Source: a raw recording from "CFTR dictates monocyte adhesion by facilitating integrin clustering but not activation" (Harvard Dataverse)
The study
The authors ask how the chloride channel CFTR, mutated in cystic fibrosis, affects monocyte adhesion through integrins. Flow-chamber recordings were made on three days, with or without the chemokine CCL2 and with 0, 10 or 50 uM CFTR inhibitor.

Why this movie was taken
It is one of several fields without CCL2 (inferred from the folder label) or inhibitor, for comparison with treated cells. The monocytes' source is not recorded for this assay; other folders use human blood monocytes. The paper describes a chamber coated with P-selectin and ICAM-1. Transmitted light with DIC-like relief, no fluorescence; integrins are not labelled. Dark bands at top and bottom appear to be channel walls. Flow is inferred to run right to left; shear stress and time since perfusion began are unknown. 200 frames, 0.3 s apart (every third raw frame, so fast movements may be missed), 0 to 59.7 s, no printed clock; about 0.97 um per pixel (inferred), about 0.5 mm across. No registration or shading correction. 'Rolling' names the assay, not each cell's behaviour. Nobody chose this field for what it shows; it may be uneventful.

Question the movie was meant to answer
How do monocytes behave on this surface under flow without chemokine or inhibitor, and which, if any, roll, stay put or detach?

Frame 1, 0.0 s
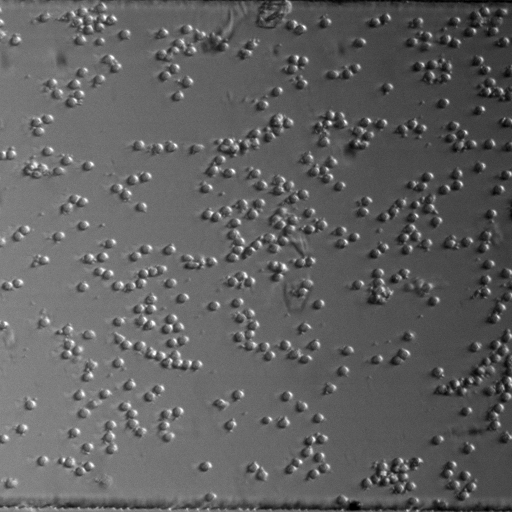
Monocytes have collected in large numbers, several hundred in this field, on a chamber floor that stands in for inflamed vessel wall. In other leukocyte work, PSGL-1 on the cell's microvilli binds P-selectin through fast, short-lived bonds, so flow turns a captured cell forward as bonds break at its rear and form at its front. Integrins such as LFA-1 and Mac-1 then hold ICAM-1, weakly while bent and inactive, firmly once extended. CCL2 normally speeds that switch through its receptor CCR2, but in neutrophils P-selectin binding alone can extend nearby integrins within a second (PMC9692129). Without chemokine or CFTR inhibitor, this field therefore probes baseline adhesion: selectin bonds plus whatever integrin activity the cells bring or P-selectin induces.

The monocytes are still nearly spherical, roughly 11 µm across, with no broad lamellipodia, so they have not visibly spread or polarized for crawling. Many sit singly, but others form chains and clumps, perhaps because attached cells capture passing ones through L-selectin and PSGL-1, or because they arrived as aggregates. Small bodies on some cells could be platelets, which might bridge neighbours through their own P-selectin, or blebs or cell fragments. A round shape fits rolling, arrest or simple settling equally well, so only displacement over the coming frames can separate these.

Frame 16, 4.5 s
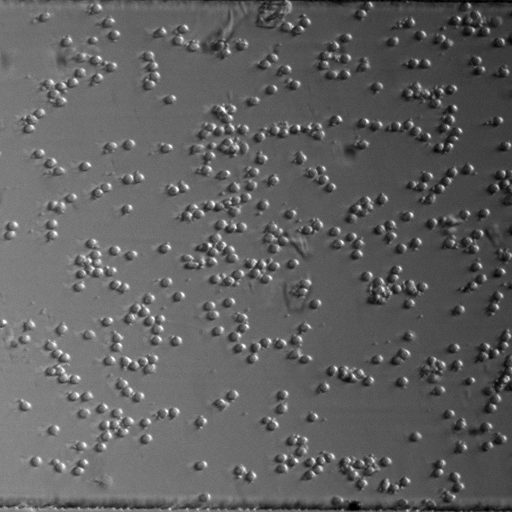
Many monocytes are now creeping downstream in the manner of selectin rolling, while a minority hold firm. One well-isolated cell advanced about 16 µm, mostly in one early step, then almost stopped. Such stop-and-go motion fits a few bonds failing and re-forming, although rotation is not resolved over so short a path. Most other single cells shifted about 2–15 µm in 4.5 s, whereas blurred bodies pass much faster, probably cells in free flow. Being slower than these weakens the idea of simple settling.

Several single cells and some clumps kept their positions throughout. Longer-lived P-selectin tethers, basal integrin–ICAM-1 binding or nonspecific sticking could each hold them, so arrest without CCL2 does not by itself show integrin activation.

Many aggregates are transient: one small cluster covered roughly 90 µm in several lurches, pausing each time it met slower neighbours, and others opened into chains or gathered new cells beside stationary clumps. Collisions, reversible cell–cell tethers and greater drag on clusters probably drive this sorting. The cells remain round, with no visible spreading.

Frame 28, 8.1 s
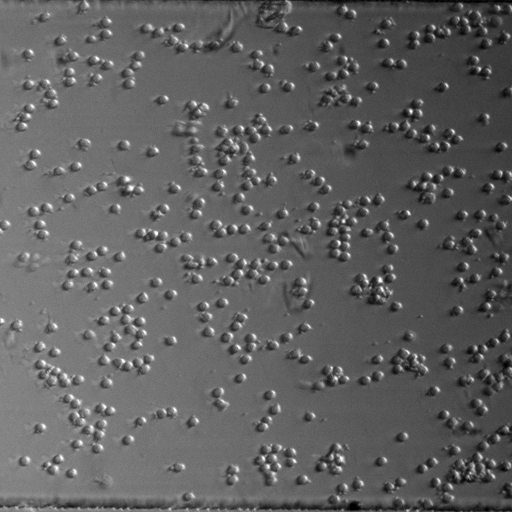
Most monocytes remain weakly tethered: isolated cells crept about 3–13 µm downstream in 3.6 s, roughly 1–4 µm/s, consistent with selectin bonds repeatedly breaking and re-forming. A few cells and the cores of two large clumps still hold position, but the same alternative causes of arrest remain open.

Clumps behave as loosely coupled rafts. Cells upstream of the anchored central clump catch up and pile against it, while members at its edge pull away, including a small group that slid about 25 µm. Streaked cells just downstream at the end are moving fast, perhaps freshly released. What appears to be one cluster lunged about 40 µm between 5.1 and 5.7 s, leaving slower neighbours in place, then slowed to 10 µm/s or less. Its sudden slowing suggests bonds failed together and the surface or neighbouring cells recaptured it.

Another dense cluster has arrived from upstream, so delivery continues. The cells show no visible spreading, and without labelled integrins, stable arrest cannot be assigned to them.

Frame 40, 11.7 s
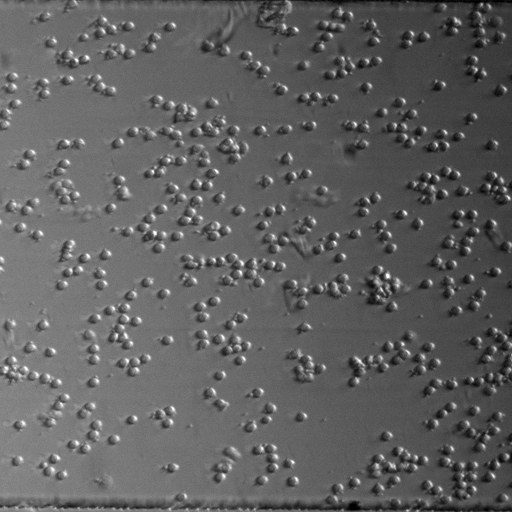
Collisions now decide where many monocytes stop and when they let go, while single cells keep their slow stop-and-go creep. Isolated cells advanced from almost nothing to about 26 µm in 3.6 s, up to about 7 µm/s, and at least one did not visibly move. That spread fits weak selectin tethering with differing bond numbers per cell, though bonds are unseen.

On the upstream side, a loose cluster drifted into an anchored clump and compacted against it, overlapping its cells. Just before, several cells had slipped from that clump's downstream side, then held beside stationary neighbours for over 2 s. A second clump was joined by fast cells at about 9.3 s; its leading part then broke away and caught a downstream pair, while the rest strung out into a chain. Impact and added drag probably overloaded its tethers, though spontaneous bond failure could do the same.

Such recapture shows that release is often brief, but cell–cell contact may explain it as well as P-selectin. Cells remain round, without visible spreading.

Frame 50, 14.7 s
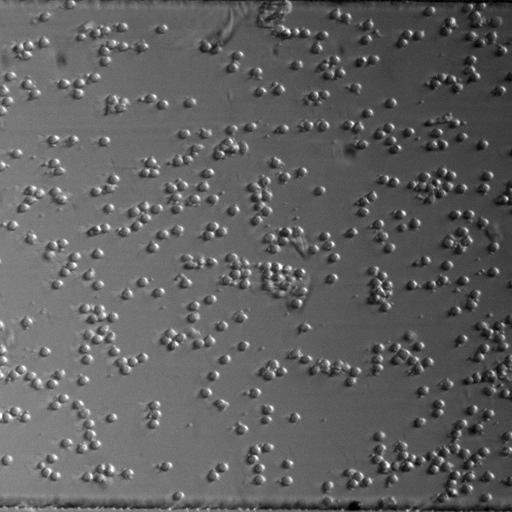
The anchored clumps are failing and re-forming as rafts. The dense clump upstream of centre lost members as it broadened into a column that stayed behind. Cells just downstream gathered at about 13.2 s, then slid into a compact pile by 14.1 s, some blurred and probably stacked above the floor. They slowed to a near stop at a fixed, fibre-like or scratch-like structure, so this pause may be mechanical trapping as much as adhesion.

Another cluster came apart in two steps. It absorbed neighbouring cells while slowing to roughly 15 µm/s and was approached by fast, blurred cells at 14.1 s. By 14.4 s its lower part had become a streak and its upper part still held; by 14.7 s that remainder had slid about 35 µm and left two cells in place. Impact or added drag probably ruptured the tethers, though contact itself is unresolved, and the members clearly differed in hold.

Isolated monocytes still mostly crept 2–14 µm in 3 s, about 1–5 µm/s, consistent with selectin rolling. A few single cells and one small clump barely moved, so displacement gives no sign of a general shift toward firm arrest.

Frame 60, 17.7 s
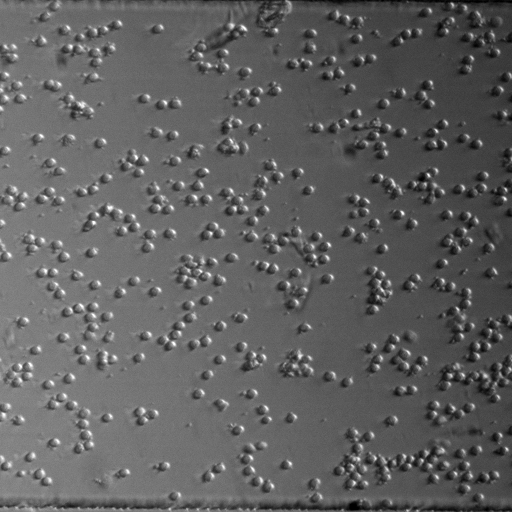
The pile at the fixed structure has let go almost as a unit, showing that most of its cells had little hold on the floor. At 15.0 s it was a streak crossing slower monocytes; by 15.3 s several cells remained at or near the structure, while a raft of similar size, evidently the same one, lay roughly 190 µm downstream. Its peak speed, near 500 µm/s, is too fast for selectin rolling. Stacked cells probably had few surface bonds and caught more drag. The raft then slowed to about 80 µm/s by 15.9 s and to about 20–30 µm/s among resident cells, suggesting brief surface or cell contacts, before leaving by 16.8 s. So the earlier pause was temporary for most, although trapping may still explain the remaining few. The residents in its path largely stayed.

Elsewhere, a nearly stationary group caught cells sliding in from upstream and became a compact clump, supporting cell-assisted capture. Most isolated monocytes crept only 2–11 µm in 3 s and a few held position. None visibly spread; the integrin contribution remains untested.

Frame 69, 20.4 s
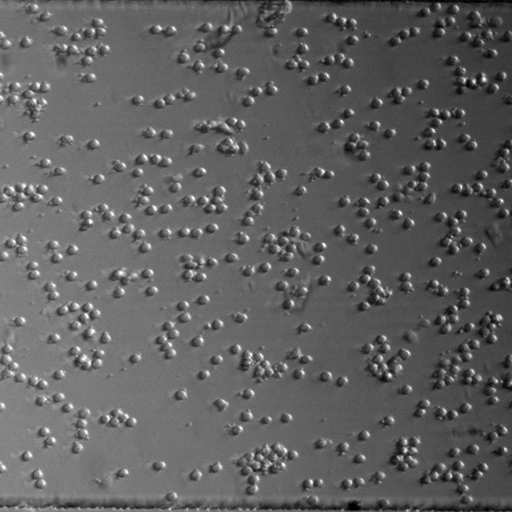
The long monocyte chain near the lower channel wall has split, and its two parts show that adhesive load is shared unevenly. By 18.6 s its downstream cells had packed into a raft, which then slid about 30 µm in 0.6 s, some cells blurred and probably lifted off the floor. It slowed to roughly 15 µm/s, then moved on and met a short chain of slower cells. The upstream part compacted too, but crept only about 9 µm/s, so probably more of its members keep floor bonds.

Nearby, cells arriving from upstream bridged two clusters into one band, which parted by 20.4 s. Such cell–cell links are evidently short-lived, whether through selectins, platelets or simple crowding. In one pair, the leading cell swept away within about 0.3 s while its neighbour moved only a few micrometres, showing sharply different hold under similar flow.

Isolated monocytes mostly advanced 2–9 µm in 2.7 s, and about a fifth barely moved. That proportion has not grown since the first seconds, so displacement gives no sign of progressive arrest.

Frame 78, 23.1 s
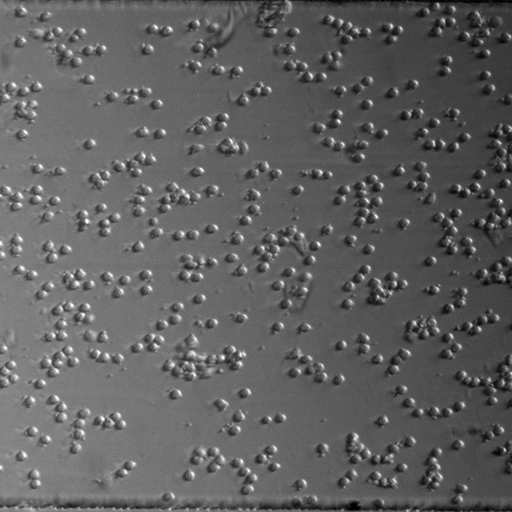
Floor-bound monocytes now outlast a collision that carries their neighbours away, so hold differs strongly even inside one clump. Between 20.4 and 21.0 s a blurred upstream cluster vanished from its place and a raft appeared about 110 µm downstream, probably including the same cells (up to roughly 300 µm/s), having swept through a looser cluster and apparently taken some of its cells along. The raft braked to about 90 µm/s, met a slower clump at 21.3 s and had merged with it by 21.6 s. The combined mass held until 22.5 s, then moved about 65 µm within 0.3 s, carrying the slower clump with it, and almost stopped again. At least five cells around the junction stayed behind, displaced only about 0–11 µm. Bonds to the floor therefore seem to outlast many of the links between cells here.

The large raft near the lower wall also opened into a loose chain with fewer cells, while two residents beneath it barely moved.

Isolated monocytes mostly crept 3–12 µm. Several that did not move have irregular outlines or small attached bodies, perhaps platelets or damage, so their arrest need not involve integrins; others with such bodies did move.

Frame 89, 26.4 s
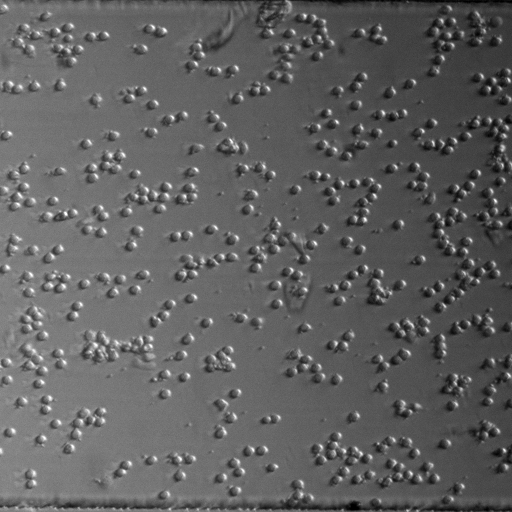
The large raft in the lower half behaves like a stick-slip body: its few floor bonds hold, then fail in part. By 23.7 s it had separated from about seven cells at its upstream end. Its main mass then compacted almost in place until 25.2 s, creeping only about 4 µm/s. After 25.5 s it split: the leading half lunged roughly 40 µm within 0.3–0.6 s, while about half a dozen cells at its rear hardly moved. By 26.4 s the leading half had slowed to about 10–20 µm/s against two monocytes that had scarcely moved throughout. They probably acted as a brake, though new floor bonds could do the same. Packing before release probably put more drag on fewer bonds, but no arriving cells visibly triggered it.

The shed upstream cells drew into a tight heap while advancing only about 10 µm, showing again that hold varies within one raft.

Isolated monocytes mostly crept 2–13 µm in 3.3 s, and a few with small attached bodies stayed put. None visibly spread, so rolling-like creep persists without a general shift to arrest.

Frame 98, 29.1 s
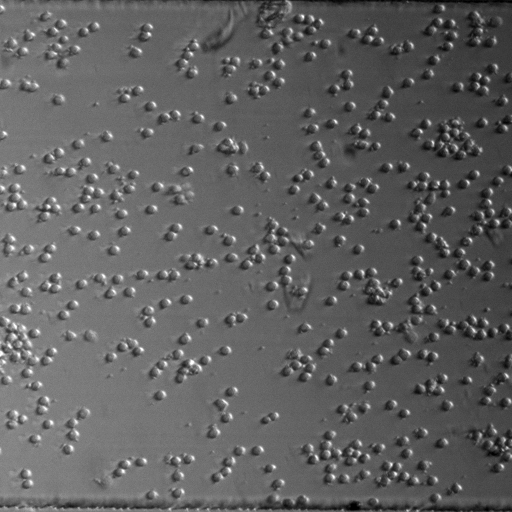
Resident monocytes with stronger hold are now acting as brakes for rafts that break loose. The raft caught at 26.4 s released again within 0.6 s; its two halves streaked together and, by 27.3 s, packed among slower cells roughly 65–110 µm downstream. The heap then crept only a few micrometres in 1.8 s, although cells leaving the field would be missed. A tight group left behind upstream crept about 10 µm, so the raft's members held unequally.

A smaller clump barely moved until 28.5 s, having lost one leading cell, then slid about 20 µm in 0.3 s and halted among single cells. Upstream, another raft slid and compacted against residents that moved only 2–3 µm. These stops beside neighbours favour cell-assisted capture, probably by contact and P-selectin together; the bonds remain unseen.

Isolated monocytes mostly crept 2–7 µm in 2.7 s, and about a fifth barely moved. None visibly spread, but spreading normally comes after integrin-mediated arrest, so its absence does not exclude integrins from these brief stops.

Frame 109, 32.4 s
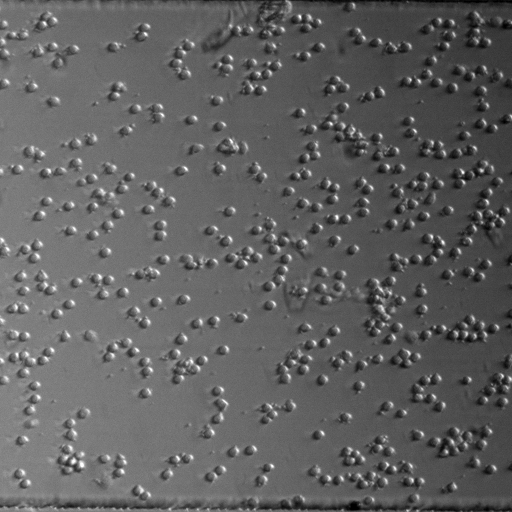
Capture beside resident monocytes now follows release at several sites, so rafts lose their hold on the floor without fully losing contact with the surface layer. Most of the heap at the downstream edge left by 30.0 s, while neighbours with stronger hold stayed. Near the lower wall, the leading part of a clump broke away after 30.6 s, moved about 85 µm within 0.3 s (near 280 µm/s) and packed against residents that had moved only 0–3 µm. That hold lasted under a second: by 31.5 s the raft had shot on by more than 100 µm, leaving those residents in place, and slowed again beside another small group. A smaller group slid about 35 µm and stopped beside a nearly stationary pair. A large upstream raft also slid roughly 90 µm into slower cells, leaving stragglers behind.

At the central-right clump, arriving neighbours formed a bridge by 31.2 s. By 32.4 s several cells had slipped off downstream, some blurred, while the core held as a column. Added drag probably selected the weakly bound members.

Isolated monocytes mostly crept 3–14 µm in 3.3 s and a few stayed put, without visible spreading, still consistent with weak, unequal tethering.

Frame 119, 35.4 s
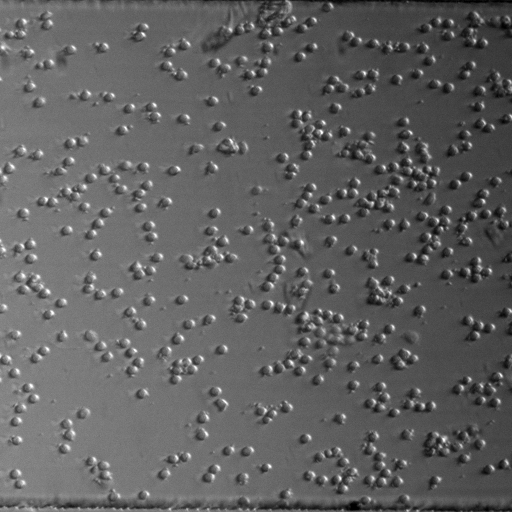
The central-right column that held at 32.4 s has now split, showing unequal hold inside a core that had looked firmly attached. By 33.0 s one half was slipping away; it slid about 60 µm by 34.5 s and nearly stopped, while the other half moved at most a few micrometres. A separate raft just upstream let go after 33.3 s, advanced in steps that peaked near 150 µm/s, and by 35.4 s had packed against the detached half. Some cells there are blurred, probably stacked above the floor with few surface bonds.

Cells shed earlier from the column paused at the fixed structure; most then left, and several seem to have joined a slow downstream pair. Higher up, an upstream raft compacted among slower residents, whereas a downstream clump near the lower wall disappeared within 0.6 s.

Isolated monocytes mostly crept 2–15 µm in 3 s; a few stayed put, and none visibly spread. Prolonged holding can therefore still end abruptly, so it need not mean integrin-mediated arrest.

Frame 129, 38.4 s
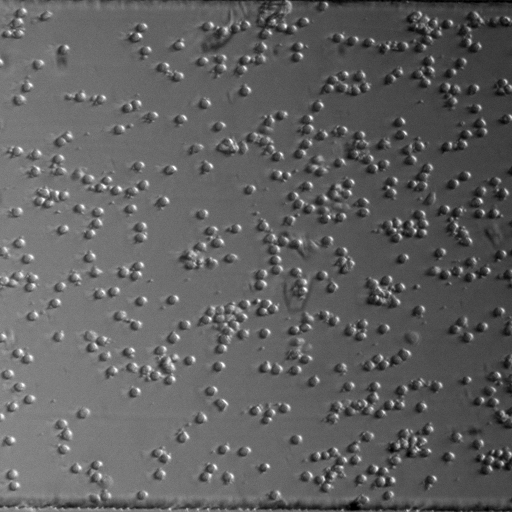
Adhesion keeps failing in rafts and being caught by slower neighbours, without settling toward arrest. The raft stacked below the fixed structure at 35.4 s split within 0.6 s: its mass shifted about 65 µm, fastest in the first 0.3 s (roughly 150 µm/s), leaving several cells behind. It then compacted onto a slow downstream group and decelerated to about 10–20 µm/s by 38.4 s. Gradual braking suits progressive tether formation, neighbour drag, or both.

A second raft, upstream and higher, held until 36.3 s, then slid about 45 µm by 36.9 s and packed against a nearly stationary cluster. After 37.5 s part of that combined mass slipped on, its cells partly blurred, while others stayed. Load passed on by newcomers probably stripped the weakest members, though chance bond failure could look similar. One compact clump between these paths moved at most a few micrometres.

Fresh clumps entered near both walls. Isolated monocytes mostly crept 2–12 µm in 3 s; a few, one smoothly round, did not move. Attached bodies or damage therefore cannot explain every hold. None visibly spread.

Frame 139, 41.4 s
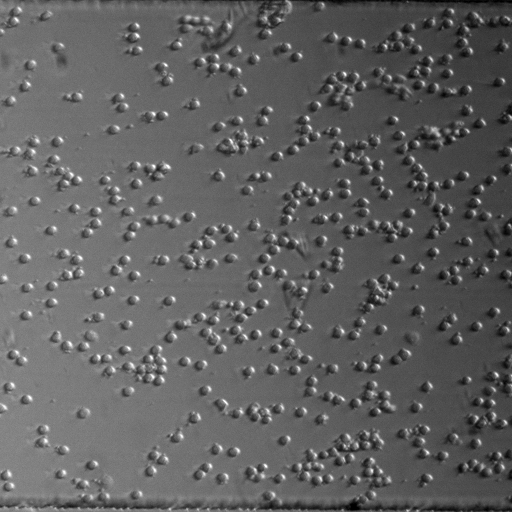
Adhesive load is again failing unevenly. The raft that had braked by 38.4 s stacked its leading cells as they advanced at roughly 20–25 µm/s until 40.5 s, then lost them within 0.3 s, when streaked cells appeared farther downstream. A looser, slower group stayed behind. Stacked cells probably had few floor bonds and more drag, so braking delayed release rather than leading to arrest.

Higher up, about five cells separated from another cluster, crept roughly 20 µm from 39.9 to 40.5 s, then surged about 90 µm in 0.3 s (near 300 µm/s). By 41.1–41.4 s probably the same cells formed a slow chain, so capture followed very fast motion; floor P-selectin and cell contact could both contribute.

Nearer the lower wall, a raft slid about 45 µm by 39.6 s, partly blurred, then crept at only about 1–6 µm/s as a packed heap, showing that compaction need not trigger immediate release. Isolated monocytes mostly crept 2–11 µm in 3 s; a few stayed put, and none visibly spread.

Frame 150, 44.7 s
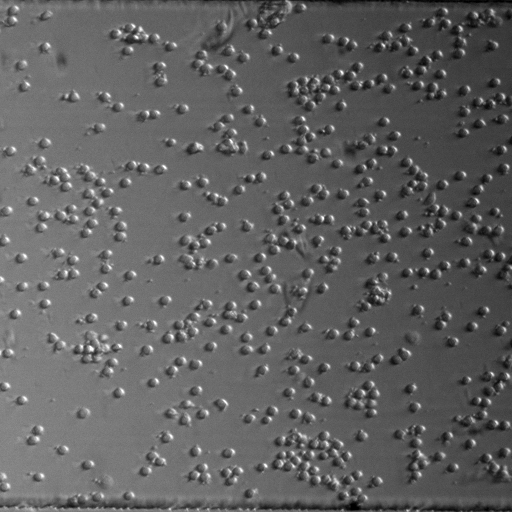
Detached rafts still vary in fate, some lost to flow and others caught by slower monocytes. A stacked raft in the upper-right region shifted about 35 µm by 42.0 s, its cells strongly blurred and probably lifted off the floor, and no intact raft was recognizable by 42.6 s. The single-file monocytes it had adjoined moved only a few micrometres, so floor bonds again seem to outlast cell contacts.

Just above, the leading cells of another raft slid, then nearly stopped by 43.2 s, and those behind caught up and packed against them. Near the lower wall, a packed raft let go after 42.0 s, blurred as it slid tens of micrometres, and by 42.6 s held as a loose, mostly single-layered sheet for 2 s. More cells touching the floor probably means more tethers sharing the load. Downstream, a tight heap barely moved until 43.5 s, then slid about 50 µm in steps by 44.7 s, mixing with slower cells on the way.

Isolated monocytes mostly crept 2–11 µm in 3.3 s, a few stayed put, and none visibly spread.

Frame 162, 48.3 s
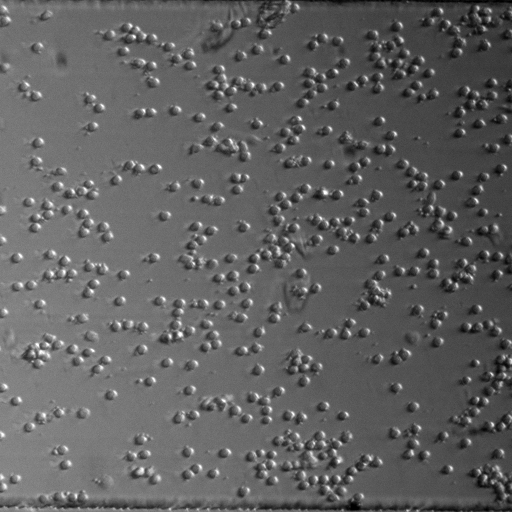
Rafts keep losing their hold, but braking now often depends on the resident monocytes they meet. A ring-like clump in the lower centre slid about 65 µm from 44.7 to 45.9 s, packing against slower cells on its way. By 47.1 s it had slowed beside an angular, previously stationary monocyte, leaving several cells upstream; its front is now partly blurred, probably stacked above the floor. Just above, blurred cells arrived at 47.1 s and by 47.7 s formed a heap around residents, so capture can take under a second.

In the upper centre, a large raft split. Its blurred leading part slid at about 50 µm/s, then slowed progressively as it opened into a loose group among resident cells. As more cells regain the floor, more tethers probably share the drag. A clump farther downstream stayed compact while advancing roughly 15 µm/s and leaving cells behind, so braking is not universal.

Isolated monocytes mostly crept 2–18 µm in 3.6 s, a few stayed put, and none visibly spread.

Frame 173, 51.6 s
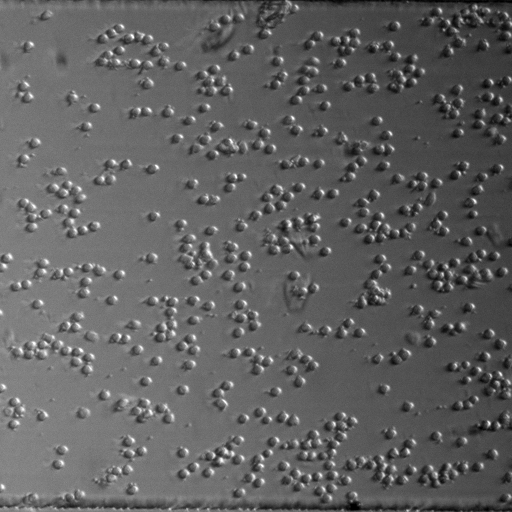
Braking beside resident monocytes again delays release rather than ending in arrest. The blurred-front raft noted at 48.3 s slid about 25 µm by 48.9 s onto a slow pair and came into focus, its cells now individually resolved, probably as they settled on the floor. It barely moved until 50.4 s, then broke loose, strongly blurred at 51.0 s. By 51.6 s it was about 40 µm farther downstream and sharper, while an angular monocyte and two others stayed behind. Regaining the floor therefore does not guarantee hold, which weakens my earlier load-sharing explanation.

The compact clump just upstream opened into a chain and divided: its leading cells advanced roughly 40 µm to slower neighbours, while the rear moved only a few micrometres. Higher up, cells leaving the central group packed against almost stationary residents, and a blurred pair that slipped from another heap stopped within about a second.

Isolated monocytes mostly crept 3–12 µm in 3.3 s, a few stayed put, and none visibly spread.

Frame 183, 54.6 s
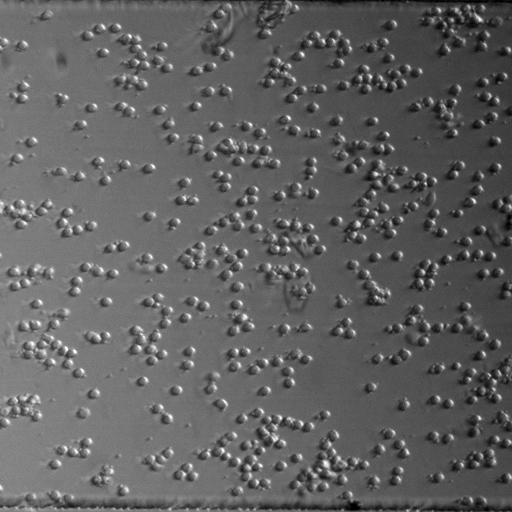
Stacked rafts are still failing before individual floor-held monocytes do. In the right half, a raft compacted until 52.8 s, then its downstream, probably stacked part broke loose. Streaked cells swept past a tight heap that shifted at most about 8 µm, and by 53.7 s a blurred raft, probably the same cells, had reached the fixed structure, about 100 µm in 0.9 s. They slowed there, came into focus and opened into a loose line beside residents by 54.6 s. Trapping, cell contact or new P-selectin tethers could each have braked them. About seven cells left behind held until 54.0 s, then slid roughly 15–20 µm as a compact group.

Near the lower wall, another heap slid about 35 µm in the last 0.6 s into slower cells. At the downstream side, a cluster advanced about 115 µm over the interval, leaving two members that moved far less.

Isolated monocytes mostly crept 2–12 µm in 3 s, a few stayed put, and none visibly spread: baseline hold remains weak, unequal and reversible.

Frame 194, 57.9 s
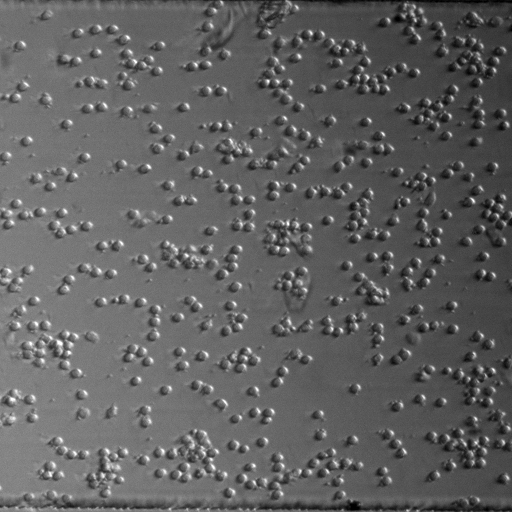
The raft near the lower wall shows the full cycle in about 3 s: release, partial capture, failure and recapture. What is probably the same blurred mass advanced roughly 95 µm between 55.2 and 55.8 s (peaking near 250 µm/s), slowed among resident monocytes, surged again after 56.4 s, then packed around a small, nearly stationary downstream clump by 57.3 s. Its two slow phases coincide with neighbours, favouring contact-assisted capture, though floor P-selectin could contribute. Behind it, slower chains closed into a new heap by 57.9 s, while streaked cells swept past at 57.3 s.

Farther downstream, a raft of about six cells paused beside a round monocyte, then left within 0.6 s. That monocyte barely moved and the next group downstream grew denser, so cell–cell links again gave way before its hold on the floor.

Isolated monocytes mostly crept 3–14 µm in 3.3 s and a few, including an angular one, stayed put. None visibly spread; approaching one minute, baseline adhesion remains reversible rather than progressing to general arrest.

